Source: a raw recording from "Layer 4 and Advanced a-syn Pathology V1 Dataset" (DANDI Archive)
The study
Alpha-synuclein preformed fibrils, which seed Lewy-like aggregates, were injected into mouse primary visual cortex (V1). Neuronal calcium was then imaged in vivo, to follow layer 4 activity 3-6 months after injection and, in other mice, a later stage of pathology.

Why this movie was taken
It is one of many visual stimulation runs, here 5 months after injection in a live Scnn1a-Cre:GCaMP8s mouse. The file does not say whether this mouse received fibrils or was a control. DG is read as drifting gratings; stimulus times are not stored. Two-photon imaging shows GCaMP8s, targeted mainly to layer 4 excitatory neurons; it brightens when they fire and does not label aggregates. Left: fluorescence, fixed contrast, gamma 0.8. Right: the same field as dF/F above each pixel's 30th percentile, black 0% to white +116%; fine speckle is noise and embossed edges are tissue motion. The clip covers 0-59.6 s in 150 frames, 0.4 s apart, each averaging 4 raw frames (10 Hz), so faster events are blurred. It is an excerpt (raw frames 585-1184 of 1500), rigidly aligned, downsized and smoothed. Spatial scale is not recorded; orientation may be rotated or mirrored. The excerpt was not chosen for its content and may be uneventful.

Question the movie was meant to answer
Which labelled cells, if any, change in calcium signal during the run, when, and is any change shared across the field?

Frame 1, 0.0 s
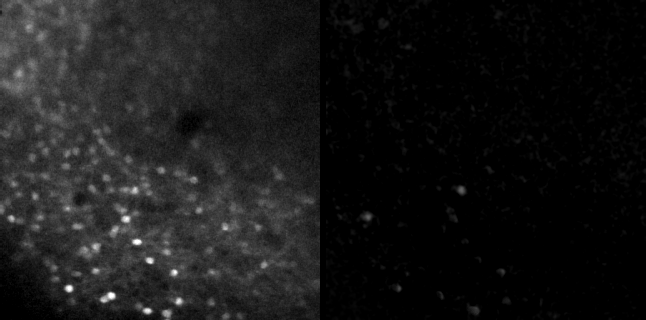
Layer 4 excitatory neurons of V1 take in visual input arriving from the thalamus and pass it on, mainly to layer 2/3. In other work, a drifting grating drives mostly the cells tuned to its orientation and direction, so activity is normally sparse. Each spike burst opens voltage-gated calcium channels; GCaMP8s binds the incoming calcium and brightens within tens of milliseconds, then fades as calcium is pumped out. The run can show which cells fire and whether they fire together. Alpha-synuclein aggregates could disturb that balance through synaptic loss or altered excitability, but they are unlabelled and this mouse's treatment is unknown.

The labelled somata crowd one side of the field and thin out elsewhere, probably because the imaging plane cuts layer 4 unevenly or because overlying vessels dim the signal; the small dark gap among them is probably a vessel. The network is mostly quiet now: only a few scattered somata stand modestly above their own baseline, two of them clearly, while their neighbours and the neuropil stay near zero. Several of the brightest neurons show little dF/F, so their brightness probably reflects high indicator expression or steady calcium rather than a new burst. One frame cannot tell whether the active cells are rising or decaying.

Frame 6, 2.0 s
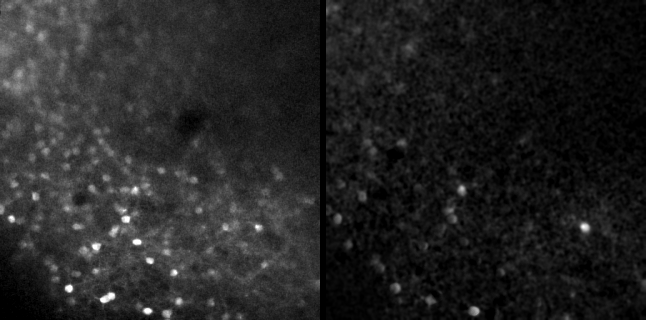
Individual layer 4 neurons are firing at staggered times, rather than the population bursting together. One soma in the sparser region, away from the main cluster, is silent until 1.2 s, jumps well above baseline by 1.6 s and is still bright at 2.0 s, as expected when a spike burst drives calcium in faster than the cell can clear it. At the cluster's outer edge, a soma at baseline at 0.0 s is strongly raised by 0.4 s and stays up to 2.0 s. Another, near the upper border of the cluster, also turns on by 0.4 s, holds to about 0.8 s, then fades as firing stops and calcium is pumped out. Two cells already raised at the start remain active, so they are probably still spiking, while one of the two clearest at the start dims.

This sparse turnover fits differently tuned cells, or ongoing spontaneous activity; without stimulus times the two cannot be separated. The faint field-wide background rises and falls between neighbouring frames, so it does not establish a shared neural event.

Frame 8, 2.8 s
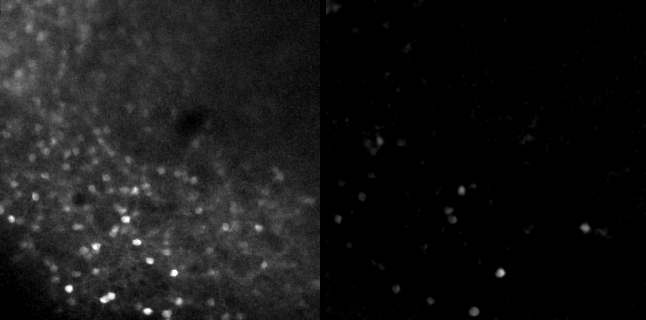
Another layer 4 neuron has joined the staggered firing. A soma deep in the main cluster, near baseline at 2.0 s, is strongly raised by 2.4 s and still raised at 2.8 s, probably after a spike burst let calcium in quickly and before the cell could pump it out. Near the upper border of the cluster, one cell in a small group of weakly active neighbours also brightens by 2.4 s. Such neighbours could share thalamic input, but one coincidence does not show it. The neuron that turned on in the sparser region stays high through 2.4 s, then dims, while several earlier active somata persist.

At 2.8 s the faint background falls abruptly everywhere, even where few cells are labelled, so a brightness or focal-plane shift is likelier than network-wide silencing. It lowers every cell's dF/F, so the modest dimming of active somata cannot all be read as calcium clearance.

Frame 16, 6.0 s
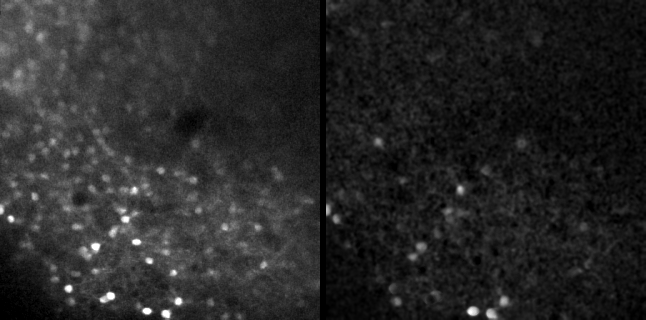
Between 3.2 and 4.0 s, layer 4 activity shifts from one small set of neurons to another, the closest thing to coordinated firing so far. Two touching somata deep in the cluster, a cell at its outer edge and two near its lower margin all brighten, probably as spike bursts open their calcium channels; the outer-edge cell active since 0.4 s strengthens beside them. Meanwhile the deep cell that fired at 2.4 s and the neuron in the sparser region keep losing signal, the first more slowly, as if firing had stopped and calcium was being cleared.

The faint background also rises, even where few cells are labelled, but a brightness change cannot raise some somata while dimming others; a small focal shift could contribute. A new grating favouring different cells would fit, as would a spontaneous ensemble.

The turnover then staggers again: an upper-border cell peaks at 4.8 s, while another lower-margin neuron strengthens from about 5.6 s. The touching pair is only slightly weaker by 6.0 s. One central neuron stays active throughout, and most cells never join.

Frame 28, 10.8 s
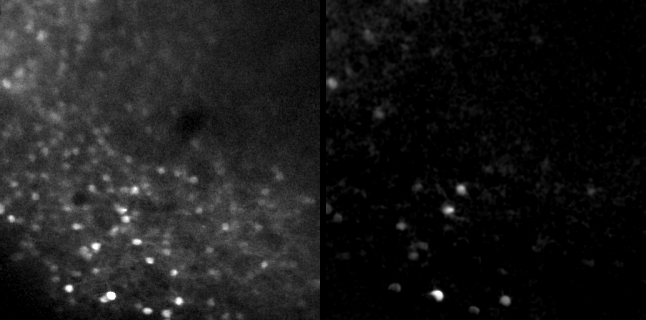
Layer 4 firing keeps passing from cell to cell, and some neurons now fire repeatedly. In the touching pair, the lower cell surges again by 6.4 s as its partner fades, then falls to about half its peak by 8.4 s and lingers there. A nearby soma takes over from 7.6 to 10.0 s, while the two brightest lower-margin cells fade as calcium is pumped out. The long-active central neuron falls near baseline by 9.2 s, recovers by 10.0 s and is strong at 10.8 s, so its firing was not continuous.

Two different close neighbours of the central neuron also take turns: one rises at 7.6 s as it weakens, the other is strong at 10.8 s as it recovers. Only the second is clearly active with it, so adjacency alone does not mean shared input. Another lower-margin soma strengthens as a cell on the sparse side fades, and one in the far upper cluster brightens.

Crescent-edged somata show that the brain shifted, possibly as the mouse moved, so weak signals between 6.8 and 10.0 s are unreliable. The background drops at 10.8 s, yet these cells stay strong, which argues for real calcium entry.

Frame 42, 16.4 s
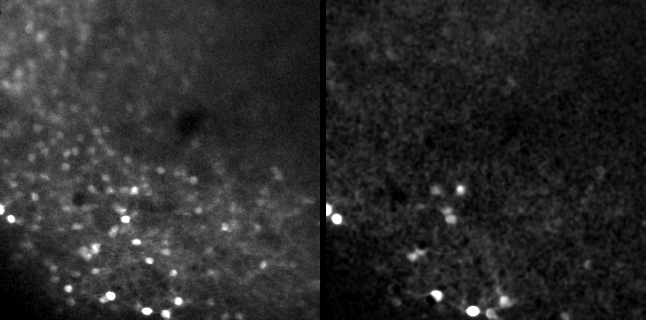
A few layer 4 neurons now fire for seconds, and by 16.4 s several are active together. A soma at the cluster's outer edge, near baseline at 12.8 s, reaches the top of the dF/F range by 13.6 s and stays there. GCaMP8s usually decays within a second, so this cell is probably still spiking rather than slowly clearing one burst. A lower-margin neuron rises from 11.6 s and holds high from about 14.4 s, while its neighbour is strongest from 12.0 to 12.8 s and fades. The neuron in the sparser region fires again more briefly, at 13.6-14.0 s.

The central neuron falls to a weak signal by 14.4 s, then recovers strongly by 15.2 s with two adjacent somata below it. The background is lowest at 15.6 s and they stay raised, so this is real calcium entry. By 16.4 s the lower cell of the touching pair that fired at 4-7 s, the outer-edge cell's neighbour and a lower-margin cell that had faded also brighten. The background rises everywhere too, inflating weak signals, but these cells gain far more. Shared input or a local ensemble could explain the overlap; most labelled cells stay out.

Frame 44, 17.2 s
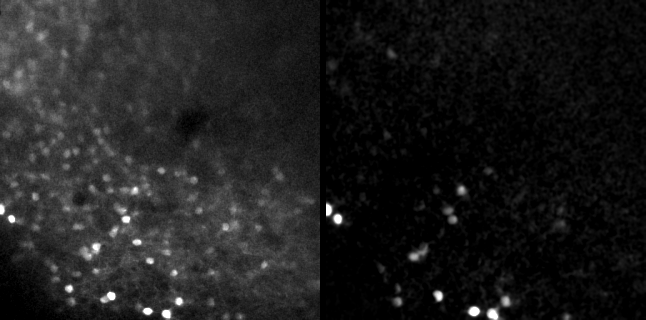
The co-active layer 4 group outlasts the field-wide brightening, which supports real firing rather than an inflated signal. The background drops sharply everywhere at 17.2 s, yet the two outer-edge cells, the touching pair, the central neuron with the two somata below it, and several lower-margin neurons all stay raised. Overlap lasting at least 0.8 s suggests continued spiking in many of them, although calcium left over from earlier bursts could contribute in the weaker ones.

Membership is still changing. One lower-margin soma, only moderately raised at 16.4 s, climbs to the top of the range by 17.2 s, so fresh spikes are probably adding calcium faster than it is pumped out. A dimmer cell further along that margin turns on by 16.8 s. The central neuron's side neighbour is already fading at 16.8 s, before the background falls, so it has probably stopped firing. The central neuron's own slight dimming may be only the background drop. This fits cells sharing some drive but starting and stopping separately.

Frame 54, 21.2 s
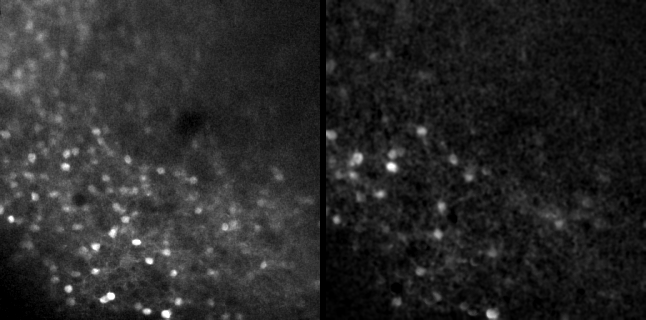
Layer 4 activity is handed from the earlier co-active group to a different set of neurons, this time over several seconds. The central neuron and the two somata below it fade between 18.0 and 19.2 s, probably as spiking stops and calcium is pumped out. In the touching pair, the lower cell fades as its upper partner surges to the top of the range by 18.0 s, then declines to baseline by 21.2 s, so these neighbours again fire separately. Another lower-margin neuron joins at 18.0-19.2 s. The outer-edge cells and most lower-margin neurons wane more gradually, so the group does not switch off together; one lower-margin cell stays bright.

In the upper half of the cluster, a few somata emerge by 20.0 s, when the background is at its lowest. Many more then rise together by 20.4 s and strengthen, one to near the top of the range by 21.2 s. This is the broadest joint onset so far, perhaps from a new grating or a spontaneous ensemble. The background rises over the same step with slight tissue motion, so the weaker gains and any neuropil signal remain uncertain.

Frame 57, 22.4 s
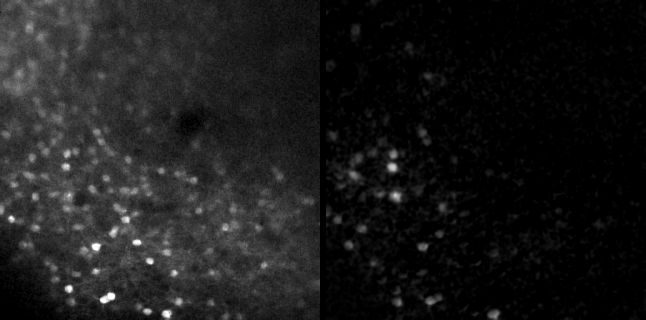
Layer 4 activity narrows to a smaller set of neurons while a few new ones join. A soma beside the small dark gap in the cluster, near baseline at 21.2 s, rises by 21.6 s, peaks around 22.0 s and stays high at 22.4 s, while the neighbour that was active before it fades. The background falls throughout, so this gain is best explained by new spikes opening calcium channels. A bright lower-cluster soma turns on by 22.0 s, and two dimmer ones near the cluster's outer edge emerge between 22.0 and 22.4 s, against the darkest background.

The strongest upper-half neuron and the cell touching it persist, so both are probably still firing. Several other members of that group, including upper-border cells, and the lasting lower-margin cell weaken, though the background drop exaggerates their loss. The set that took over by 21.2 s is therefore already splitting up: its cells may share an onset drive but differ in how long they fire. Weak, crescent-edged signals at the lower margin could be tissue shift.

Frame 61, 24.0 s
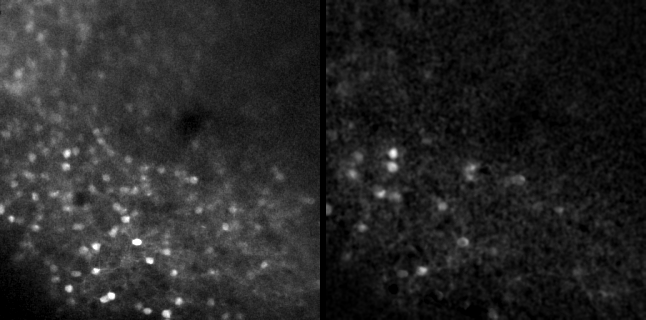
The persistent upper-half pair of layer 4 neurons changes lead. At 22.4 s the lower cell is stronger. Its touching partner catches up by 23.2 s, against the darkest background, and reaches the top of the range at 24.0 s, so it is probably still firing and adding calcium. Beside the small dark gap, the soma that peaked at 22.0 s fades despite the later background rise, as if spiking stopped and calcium was cleared, while its previously active neighbour recovers. Such trading between adjacent cells fits separate drive or tuning rather than a shared burst.

Other changes are less certain. A lower-cluster neuron brightens at 23.6 s along with a thin process beside it, and several somata, including two near the sparser region, appear at 24.0 s as others at the lower margin vanish. The gap sharpens and some somata change apparent size, so the focal plane probably shifted. Local spiking may contribute, but these gains and losses do not establish a new ensemble.

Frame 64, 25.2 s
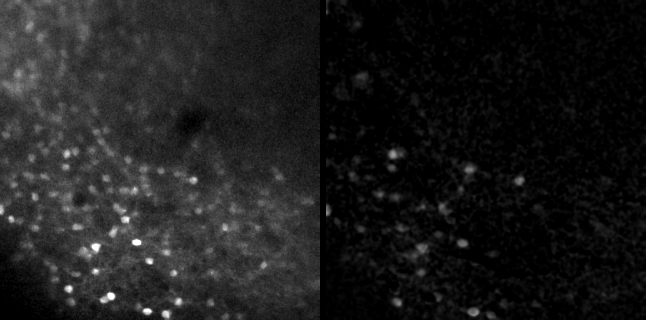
A strongly labelled layer 4 neuron in the lower cluster fires a burst large enough to show its dendrites. Only weakly raised around the soma's rim at 24.0 s, it surges at 24.4 s, along with several thin processes radiating from it. Spikes spreading back into dendrites, together with synaptic input, would open calcium channels there. By 24.8 s the processes have faded but the soma stays bright. Thin dendrites, with more membrane per volume, usually clear calcium faster, although a focal shift could also hide them; dark-edged somata show some motion at 24.8 s.

Also at 24.4 s, the pair near the sparser region strengthens, as does a soma further toward that side, so some of the gains doubted at 24.0 s now look more like real firing. In the upper-half pair, the lower cell fades while its partner stays high, again implying separate drive. By 25.2 s the background drops everywhere, so the general dimming does not show shared silencing.

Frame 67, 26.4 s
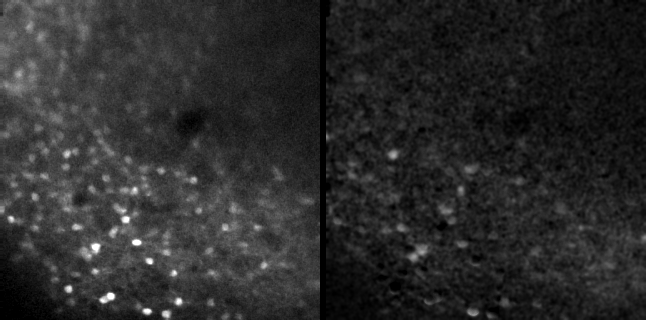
Layer 4 firing thins out again, with cells stopping separately rather than as a group. The soma toward the sparser region, clear at 25.2 s, fades by 25.6 s and stays weak at 26.4 s even though the background rises, so it has probably stopped spiking and is pumping calcium out. A strongly labelled lower-cluster soma dims more gradually, while a brightly labelled neighbour rises at 25.6 s, holds to 26.0 s and then weakens. In the upper-half pair, one cell persists while its partner fades, so that long-active neuron is probably still firing. A lower-margin cell brightens briefly at 25.6 s; another stays raised throughout.

By 26.4 s diffuse signal rises across the whole field, somewhat more on the lower sparse side. Shared input to neuropil could contribute, but the rise includes poorly labelled areas, and crescent-edged somata along the lower margin show tissue motion. It therefore does not establish a shared neural event, and the faint new spots there are doubtful.

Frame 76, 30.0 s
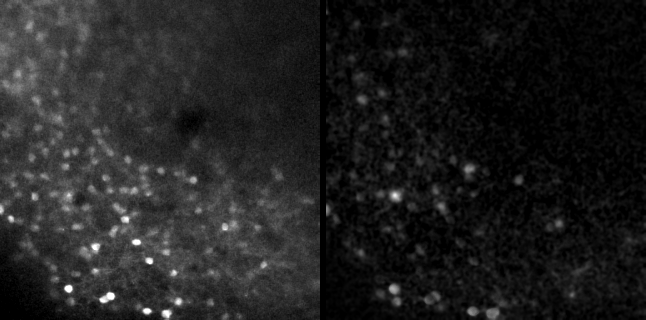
Layer 4 now produces several strong but staggered bursts. The soma toward the sparser region that was weak at 26.4 s surges by 26.8 s, stays high to 28.0 s, shows a smaller second rise at 28.8-29.2 s, then falls to a faint signal by 30.0 s. Within the first burst, the lower cell of the touching pair and a lower-margin cell also turn on, by 26.8 and 27.2 s. Another lower-margin neuron fires next, reaching near the top of the range at 27.6 s together with a long process running into the cluster. This is probably a dendrite filled by back-propagating spikes and synaptic input. The process dims while the soma stays bright through 28.8 s, the same sequence as at 24.4 s.

At 28.8 s several upper-border cells and a neuron on the sparser side brighten together, with haze near that neuron. More cells rise at 28.8-29.2 s than in any earlier group, though mostly weakly. Shared input could explain this, but the background rises too. One upper-border spot persists while the others fade, so durations differ again. By 30.0 s the background is darker, yet a soma beside the small gap jumps up, best explained by fresh spikes. Motion at 27.2 s makes weaker changes then unreliable.

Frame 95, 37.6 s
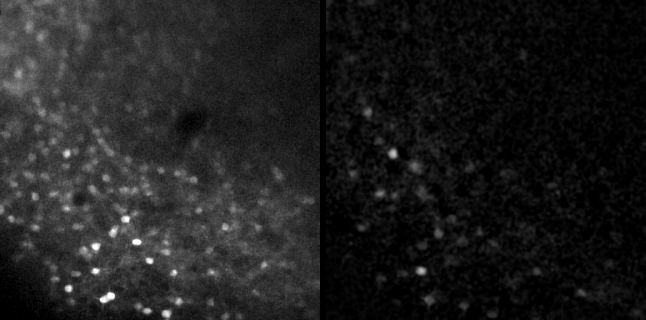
Layer 4 activity passes through a few strong bursts, and some neurons fire repeatedly. By 31.2 s the two bright lower-margin cells fade, while an upper-cluster soma and a strongly labelled lower-cluster neuron surge. The upper soma is down to about half by 35.2 s; the lower one weakens, bursts again at 34.0 s and is still raised at 35.2 s despite the dark background, then dims by 36.4 s as calcium is cleared. At 34.4 s one cell of the strongly labelled lower-margin pair also reaches the top of the range and clears by about 36.0 s.

Just below the lower-cluster neuron, a neighbour brightens at 32.4 s together with a branching process, probably a dendrite. The process is gone by 33.6 s and the soma is near baseline by 35.2 s, then the soma rises again by 36.4 s and holds. This again fits faster dendritic clearance, although crescent-edged cells at 32.4 s show that motion may contribute.

One of the upper-half pair that was active at 24 s restarts at 35.2 s, peaks near 36.8 s and stays high. Beside the small gap, the active cell slowly yields to its neighbour. Lasting, offset bursts favour separate drive over a field-wide event.

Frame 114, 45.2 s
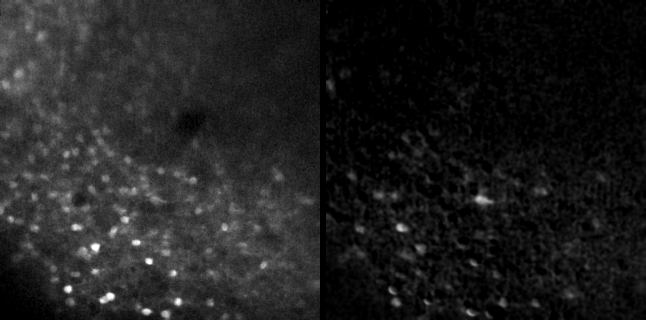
Layer 4 firing continues as separate bursts of different lengths. One cell of the strongly labelled lower-margin pair fires again, building from 37.6 s to the top of the range at 38.8 s although the background is very dark, so fresh calcium entry is the best explanation. It weakens by 40.0 s, with a smaller rebound near 41.6 s, and stays raised through 42.8 s, probably from further, sparser spiking.

The upper-cluster soma already bright at 37.6 s holds past 40.0 s and fades by 41.6 s even as the background rises, then brightens again at 43.6-44.0 s. The lower-cluster soma that was equally bright has dimmed by 38.8 s, then fires again to a peak at 41.2 s. Another strongly labelled lower-cluster neuron surges at 42.0 s, stays strong at 42.4 s as the background falls, and has lost about half its signal by 42.8 s. The upper cell of the touching pair bursts briefly at 44.4 s.

By 45.2 s a soma below the small gap brightens, as does an elongated source deeper in the cluster, possibly a soma with a short stretch of dendrite. Crescent-edged cells at 44.0 and 45.2 s show motion, which may smear or exaggerate these last gains. The background swings still show no shared neural event.

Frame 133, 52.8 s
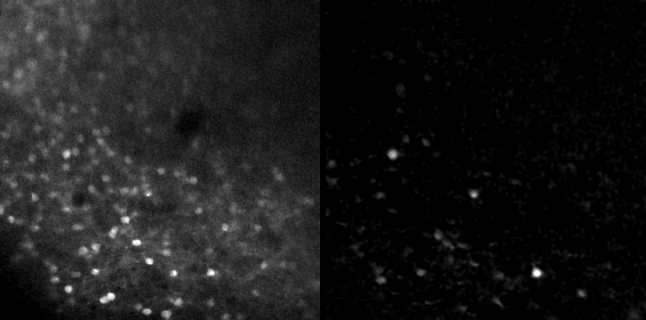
Layer 4 firing moves through short local groups and single cells. The neuron in the sparser region, last clearly active at 13.6-14.0 s, reaches the top of the range at 45.6-46.0 s and is near baseline by 47.2 s. By 46.4 s two somata on the cluster's outer edge, with a weaker source between them, are near the top together, then weaken by 47.6 s. Shared input would fit, and the full soma signals look more like calcium entry than the crescents elsewhere, though a focal shift may contribute.

Two upper-cluster somata follow at 47.6 s. One is near baseline by 48.8 s; the other, the lower cell of the upper-half pair, stays clear despite a very dark background and nearly fades by 50.4 s. Its touching partner then fires from 52.0 s, so the pair again takes turns. One cell of the strongly labelled lower-margin pair bursts at 49.6 s and is mostly cleared by 51.6 s. A compact source beside the earlier elongated one flickers from 50.0 s and is clearly raised at 52.8 s, when a lower neuron toward the sparser side is near the top of the range. Sparse-side haze is strongest at 45.6-46.0 and 47.6 s, with motion, and gone by 48.8 s, so shared neuropil input remains unproven.

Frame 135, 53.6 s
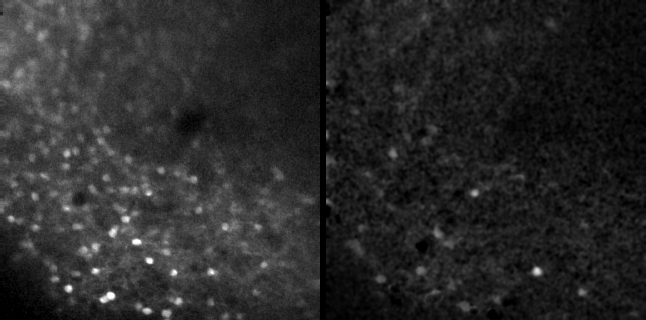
Several layer 4 neurons that were bursting are now winding down, each at its own pace, and no new strong burst replaces them. The upper-cluster soma that began firing at 52.0 s is only slightly weaker at 53.2 s but dimmer by 53.6 s, even as the background rises, which suggests that spiking slowed and calcium is being pumped out. The lower neuron toward the sparser side also comes down from its peak yet stays the strongest signal. The compact soma near the middle of the cluster is brightest at 53.2 s and only begins to dim by 53.6 s, so its burst ran later than the others. A few weaker lower-cluster cells persist.

The diffuse rise reaches poorly labelled tissue, and a strip exposed at the edge by alignment shows that the brain moved. Dark, below-baseline spots over some lower-cluster somata at 53.6 s therefore probably reflect displacement or a focal shift rather than sudden silencing. The hazy patch at the cluster's outer edge is equally doubtful, so no shared neural event is established.

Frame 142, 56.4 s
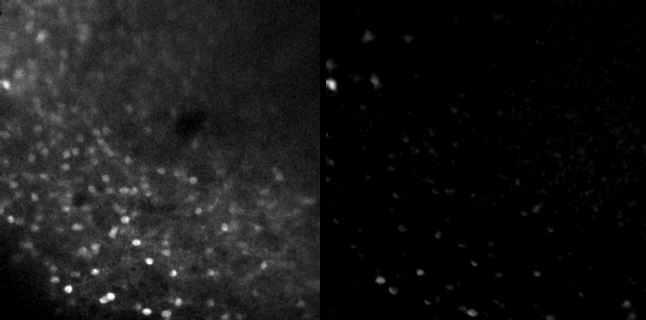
Layer 4 firing passes to new neurons, most clearly at the far upper edge of the cluster. A soma there, faint at 53.6 s, reaches the top of the dF/F range by 55.2 s and stays bright at 56.4 s despite a very dark background, so it is probably still spiking. Three dimmer upper somata emerge by 56.0 s and persist through the same drop, which argues for real calcium entry; shared input is possible.

Elsewhere bursts are shorter. A lower neuron toward the far sparse side is bright at 54.4 and 55.2 s, then decays. Two lower-margin cells are strong together at 55.2 s, one peaking at 55.6 s, and then weaken. The lower neuron near the sparser side dims, partly recovers at 55.2 s and fades, perhaps after a smaller second burst.

The mid-cluster soma falls to less than half its signal by 54.4 s and is near baseline by 54.8 s, as its burst ends and calcium is cleared. Crescent-edged cells at 56.0 s show motion, and the near-black field at 56.4 s is not evidence of shared silencing.

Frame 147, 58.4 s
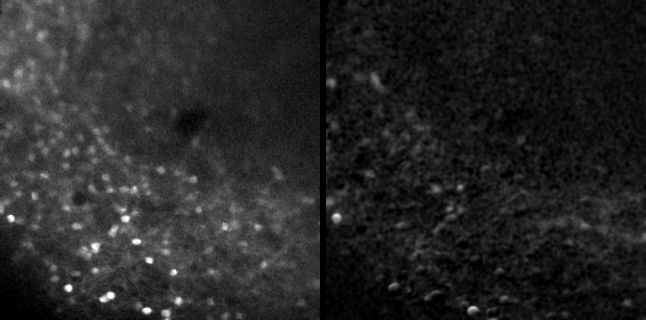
Layer 4 firing leaves the far upper edge of the cluster and reappears in a neuron at its outer edge. The strong upper-edge soma fades stepwise from 56.4 to 58.4 s, even though the background rises after 56.8 s, so its spiking was probably tapering off as calcium was pumped out. The dimmer somata above it sink to background, while an elongated neighbour stays raised and may still be firing.

The outer-edge neuron, the long burster of 13.6-20 s, shows only a crescent at 57.2 and 57.6 s, then its whole soma brightens by 58.0 s and further by 58.4 s. It gains far more than its surroundings, which argues for a fresh burst rather than displacement alone. The central neuron and its side neighbour, active together at 16.4 s, also emerge by 58.0 s and persist, possibly with weaker firing. Along the lower margin, two cells fade while another strengthens again.

At 58.4 s, streaky haze spreads across the lower sparse side. Shared input to neuropil is possible, but crescent-edged somata and the general background rise make motion or a focal shift an equal explanation.

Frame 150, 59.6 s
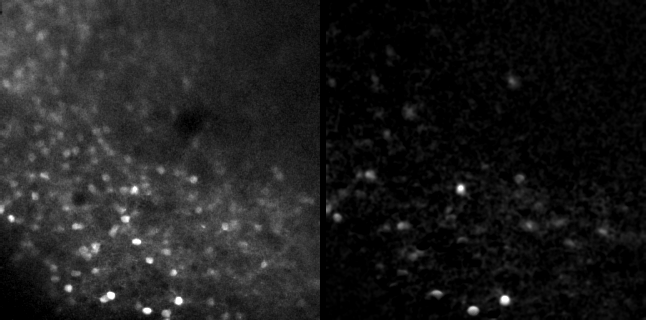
Two layer 4 neurons burst strongly as the clip ends. The central neuron, only modestly raised at 58.4 s, surges by 58.8 s and stays near the top of the dF/F range through 59.6 s despite a falling background, so it is probably still spiking; its side neighbour fades. A thin process below the bursting soma, probably a dendrite, shows at 58.8 s, weakens and is lost by 59.6 s, repeating the earlier dendrite-before-soma decay. A lower-margin neuron also surges by 58.8 s and holds, while another there keeps strengthening. Their shared onset could reflect common drive: both, like the outer-edge neuron, belonged to the group active at 15.6-17.2 s, though they are far apart and most labelled cells stay out.

The outer-edge neuron fades as calcium is cleared. The sparse-side haze narrows to a thin streak at 58.8 s, perhaps a neurite, then leaves a few weak somata, so it was not sustained neuropil activity.

Across the clip, layer 4 shows sparse, staggered bursts and brief local overlaps, with no established field-wide event; their visual or pathological cause remains undetermined.

